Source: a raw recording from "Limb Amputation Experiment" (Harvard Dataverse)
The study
The authors image the ventral nerve cord of living adult flies over many days through a window implanted in the dorsal thorax. Here they follow the axons of leg chordotonal (proprioceptive) sensory neurons in five intact flies and five whose left front leg was cut off at about day 2.

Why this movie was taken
It is one of the intact controls, for comparison with amputated flies; no leg was removed. The fly is an adult female (Act88F-Rpr/+; iav-Gal4/UAS-GFP). White is GFP in chordotonal axons: structure, not activity. The view is the front-leg (T1) region, under CO2; inferred orientation is anterior up, fly's left on image left. Frame N is day N after implantation (days 1 to 15); frame 8 is black (no data). Each frame is a standard-deviation projection of a two-photon stack of 101 planes 1 µm apart, so depth is lost; 0.472 µm/pixel, field 272 x 181 µm. Frames were rotated and shifted into alignment; black margins lay outside that day's field. Contrast is fixed without bleach correction, but detector gain was raised from frame 4 on. Daily remounting, optical clarity and bleaching can alter brightness or apparent shape, even on one side.

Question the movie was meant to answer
In a fly with all its legs, what happens to the appearance of these axons, on each side, over two weeks of repeated imaging?

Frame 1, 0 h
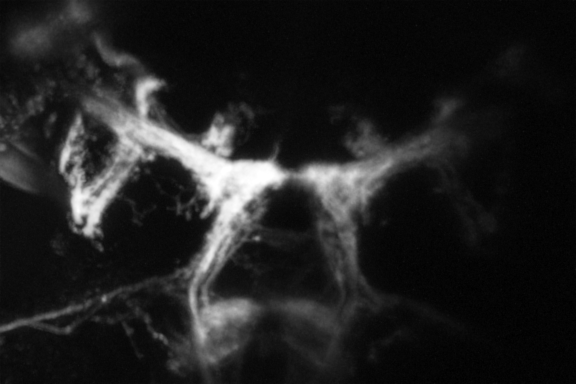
The chordotonal neurons are the fly's internal joint sensors. Their cell bodies sit in the leg, mostly in the femoral chordotonal organ, where stretch-sensitive dendrites register tibia position, movement and vibration. Only their axons enter the nerve cord, carrying those signals to local circuits that adjust posture and walking. Each axon depends on its distant cell body for proteins, organelles and survival factors such as NMNAT, so amputation should trigger Wallerian degeneration. In this fly the legs stay attached, so change should come from normal upkeep, the implant, repeated imaging, or a different view of the tissue after each remounting. The Act88F-Rpr transgene kills the indirect flight muscles, making room for the window.

On day 1 the axons look intact on both sides. A thick bundle from each front-leg neuropil runs to the midline, where the two sides nearly meet, and tracts extend posteriorly without breaks. On the fly's left, the lateral loop, probably claw-type terminals, and fine side branches are well resolved, with no obvious widespread fragmentation. The same architecture on the right is dimmer, about half as bright medially and a fifth as bright along the lateral bundle; mirrored tracts suggest uneven optical access rather than axon loss, though one projection cannot prove it. GFP shows that the axons are present, not that they are firing.

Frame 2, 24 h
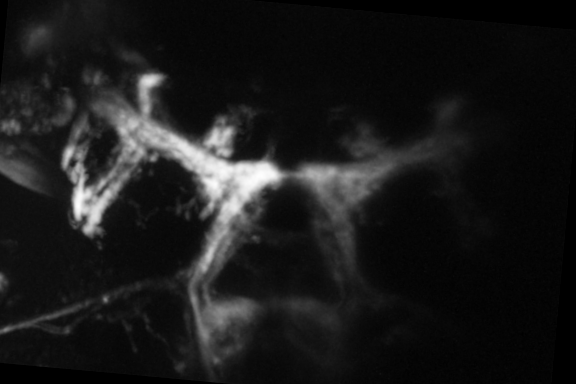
The chordotonal axons are holding their wiring in place. On the fly's left, the lateral loop, the short side branches, the anterior tuft and the posterior tracts return in nearly the same shapes a day later. This is what living axons supplied by cell bodies in an attached leg should do: GFP and membrane are replaced continually, while the mature arbor changes little.

Both front-leg neuropils are dimmer, the right more so: its medial bundle loses roughly 40% of its signal, the left about 20%. On the right the lateral branches almost vanish and the fine strands blur together, yet the main bundle and posterior tract remain continuous, without obvious beading or gaps. Both halves of the more posterior neuropil lose about half their signal too, which a lesion to the right front-leg nerve would not readily explain. Cloudier optics or a slight tilt after remounting is the likelier cause, perhaps with some bleaching. Early degeneration on the right cannot be excluded from one interval; recovery of the same branches later would argue against it.

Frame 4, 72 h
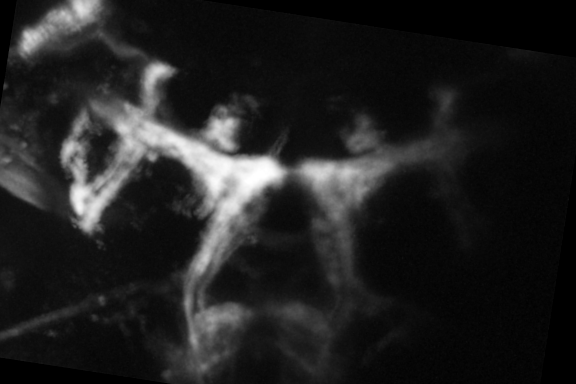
The chordotonal axons are still holding their arbors, and the right side now looks more like maintenance than early degeneration. The right anterior tuft, the lateral branch stub and the descending lateral branch have become clearer in the places they occupied before, and the main bundle still runs unbroken to the midline. Degenerating axons would be expected to fragment and be cleared, not regain the same shape. The recovery starts slightly on day 3, before detector gain was raised; on day 4 the right medial bundle gains about a third and the left only about a tenth. Gain explains part of that brightening, but probably not the difference between sides.

On the left, the loop and thick tracts persist, but the fine twigs beside them and along the posterior lateral nerve are less distinct, the nerve dimming despite the higher gain. That is probably tilt or blur, since their parent tracts are intact, though local pruning is possible. The granular tissue lateral to the loop has faded, while a textured structure farther anterior, a dim blur on earlier days, has brightened sharply. Beside it a thin curved strand leading to the left anterolateral tuft shows again along its day-1 course. Both tissue changes fit a shift in tilt or depth better than new axon growth.

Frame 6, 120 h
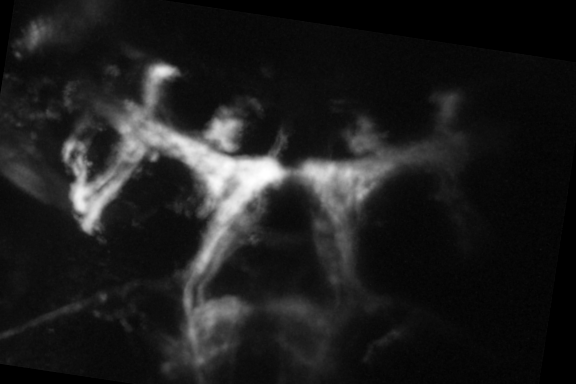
The chordotonal axons on both sides are still being maintained, and the clearest loss is local. On the left, the anterior limb of the lateral loop loses more than half its signal by day 5, leaving a hooked end, though it still shows faintly along the same path on day 6. The lateral end of the main bundle dims alongside it, while granular, probably non-neuronal material becomes more visible nearby. Light scattering or a slight tilt is the likeliest cause, though partial retraction of these terminals remains possible. Loss of the leg's cell bodies should affect far more of the arbor: when the front leg is cut, its severed taste axons leave no visible GFP in this neuropil after 48 hours (PMC5565368). Here the loop's paired strands, the anterior tuft and the posterior tracts persist.

On the right, the bundle, tuft and lateral branch keep their shapes, and medial strands are sharper, further weakening the case for degeneration. A short branch beside the right posterior neuropil also becomes clearer along the path it had on day 1. The bright anterior structure has largely faded, which fits movable tissue, not axon growth.

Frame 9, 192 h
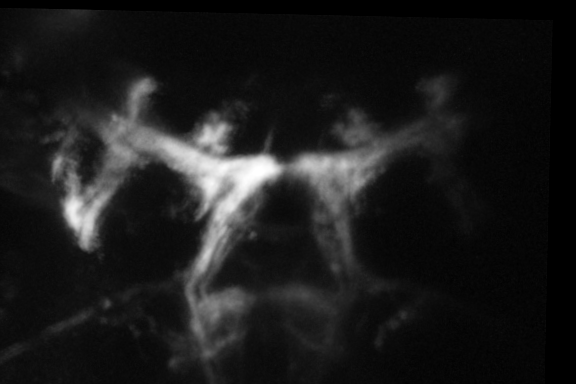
The chordotonal axons are still keeping their arbors at day 9, about a week after the amputated flies lost a leg. Other severed front-leg sensory axons are gone from this neuropil within 48 hours (PMC5565368). Here the left bundle, loop and posterior tracts remain continuous, and the right bundle, tuft and faint lateral branch keep their places, as expected while living cell bodies supply them.

The two sides change in opposite directions on day 7. The left lateral arbor softens: the paired strands of the loop's inner limb blur together, and the anterolateral tuft and the lateral end of the bundle each lose about a fifth of their signal. Meanwhile the right lateral stub brightens by more than half and the short branch beside the right posterior neuropil sharpens into a string of swellings. By day 9 the right side falls back towards its day-6 level, while the left tuft dims further and strands in the left posterior tract separate more clearly. Such a see-saw fits a side-to-side tilt better than neuronal loss. The whole arbor also appears turned by about 4 degrees on day 9, almost rigidly, so most of the displacement of loop and tuft is remaining rotation, not movement of axons. Mild loss of left terminals cannot be excluded, and the loop's anterior limb remains faint.

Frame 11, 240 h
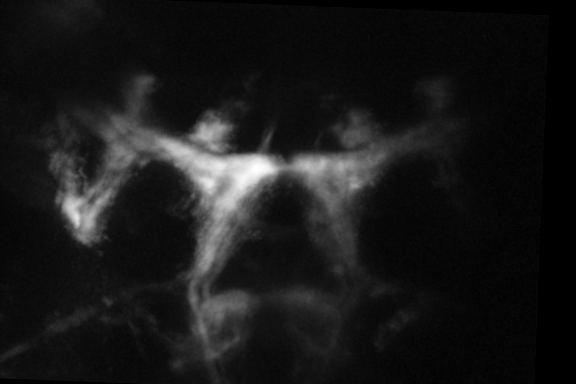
The chordotonal axons keep their wiring through day 11, and the left loop now supports that reading: its inner limb separates into parallel strands again on days 10 and 11. The blurring on days 7 to 9 was therefore mostly poor resolution rather than merged or lost axons. Fine filaments also show along the outer limb, though its anterior part stays faint.

The anterior tufts dim on both sides, as does the lateral end of the left bundle, and the right descending lateral branch, still traceable on day 10, almost vanishes by day 11. The short spur beneath the left bundle also loses definition. Because the main tracts remain continuous, tilt or scattering, perhaps with bleaching, is likelier than degeneration, but pruning of fine terminals cannot be excluded. Speckled edges on the right bundle at day 10 largely smooth out by day 11, so they do not look like progressive axon fragmentation.

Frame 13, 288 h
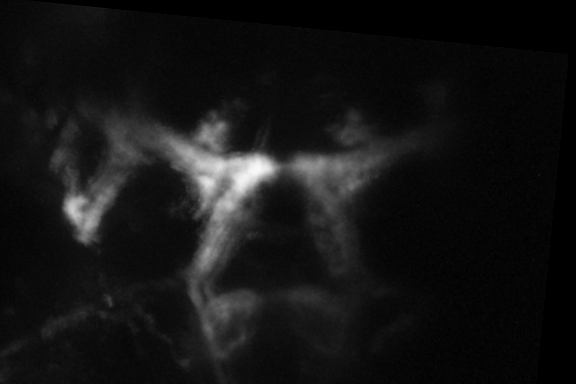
The chordotonal axons still keep their main wiring through day 13, but signal is fading at the lateral edges of both front-leg neuropils. The left anterolateral tuft is barely visible on day 12 and essentially lost by day 13; its right counterpart, unchanged on day 12, then almost vanishes too. The right descending lateral branch, still faintly traceable on day 12, can no longer be made out on day 13. If the axons feeding these regions were dying, the medial bundles and descending tracts should bead and break; instead they stay continuous. Tissue clouding the light path or a tilt is therefore likelier, although retraction of the lateral terminals is possible.

The left arbor gives the best evidence for optics. The spur beneath the bundle regains a clear edge on day 12, so its day-11 blurring was not loss, and the loop's outer limb can be followed farther anteriorly on day 13, weakening the case for early retraction there. By day 13 the right front-leg and more posterior neuropils dim together, and even the short branch beside the latter fades, again unlike a lesion of one leg nerve.

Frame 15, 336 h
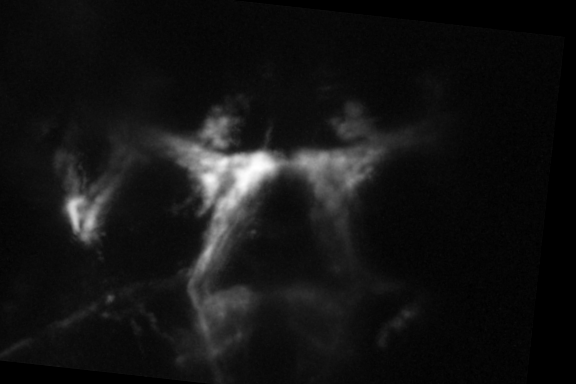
The chordotonal axons end two weeks of imaging with their main wiring still in place on both sides, as expected while living cell bodies in attached legs supply them. On day 14 the right anterolateral tuft, almost invisible a day earlier, shows faintly again in its old place before dimming on day 15, so its day-13 fading was not clearance of the axons. The short branch beside the right posterior neuropil returns too. By day 15 the left posterior tract and the tip of the lateral loop resolve into parallel strands, and the twigs beside the left bundle and along the posterior lateral nerve sharpen after a softer day 14. That recovery argues against progressive fragmentation.

Signal does fall steadily where the left bundle meets the loop, and the loop's inner limb looks thinner. The right descending tract also fades, although the right medial bundle stays textured. Such patchy, opposite changes fit tilt or uneven scattering better than loss of a leg's neurons; local thinning remains possible, and a break in the last day might not yet show. Two days should usually be enough: severed front-leg taste axons are gone by 48 hours (PMC5565368). In this control, then, one-sided dimming alone is weak evidence of degeneration.

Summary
Chordotonal neurons report leg joint position, movement and vibration. Their axons depend on cell bodies in the leg for proteins and survival factors, so attached legs should keep them alive. On day 1 (0 h) the axons formed a thick bundle on each side reaching the midline, with tufts, tracts to more posterior neuropil and, on the left, a clear lateral loop. The right side was dimmer from the start. Right lateral branches that faded on day 2 began to recover on day 3 and were clearer in their old places by day 4 (72 h), partly helped by higher detector gain. On day 7 the left lateral arbor softened while the right brightened, as a side-to-side tilt would produce; left loop strands separated again on days 10 and 11 (240 h). Left lateral signal fell from day 5 at the bundle–loop junction and from day 6 in the anterolateral tuft. By day 13 both anterolateral tufts were nearly gone, but the right one returned faintly on day 14. By day 15 (336 h) the left junction and the right descending tract were faint. The medial bundles and the left posterior tract stayed continuous. I saw no spreading fragmentation.

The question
In this intact fly the main chordotonal architecture remained recognisable on both sides for two weeks, while brightness and fine detail declined unevenly. From day 4 to day 15, at one gain, the left medial bundle lost about a fifth of its signal but the bundle–loop junction about nine tenths; the left anterolateral tuft vanished. The right kept its medial bundle, about a third dimmer, while its lateral branches and descending tract grew very faint. Other flies of the set help interpret this. All four I compared were also dimmer on the right on day 1, and another intact control lost nearly all its right front-leg signal by day 6, then partly regained it. One-sided dimming alone is therefore not degeneration. In an amputated fly the left loop instead broke into rows of dots by about day 4. The movie answers the question clearly for gross structure, but only partly for fine terminals: optics, tilt, bleaching and local retraction cannot be separated. The gain change prevents direct brightness comparison between days 3 and 4, and this is one fly.

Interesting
First, the medial anterior tufts beside the midline remain clear on both sides at day 15, whereas the anterolateral tufts fade, the right one reappearing faintly on day 14. Lateral tissue may be clouding the light path, or lateral terminals may be less stable. I favour clouding, with moderate confidence. A second fluorophore in unrelated neurons, then dissection and staining, would separate them.

Second, a bright punctum on the left posterior lateral nerve, near its side branches, stays within about 2 µm of its expected place on every recorded day, though it is weak on day 7. It may be a stable varicosity or branch point rather than a degenerative bead. I am fairly sure it persists, but unsure what it is. Sparse labelling with mitochondrial and presynaptic markers would test this.

Third, a short branch beside the right posterior neuropil, already present but dim on day 1, is clearer from day 5, brightest on day 7, dim on day 13 and back on days 14 and 15, while the right descending tract fades late. A branch that comes and goes on the same path is more likely changing with tilt or clarity than growing; my confidence in growth is low. Comparing the original depth stacks after three-dimensional registration would test it.

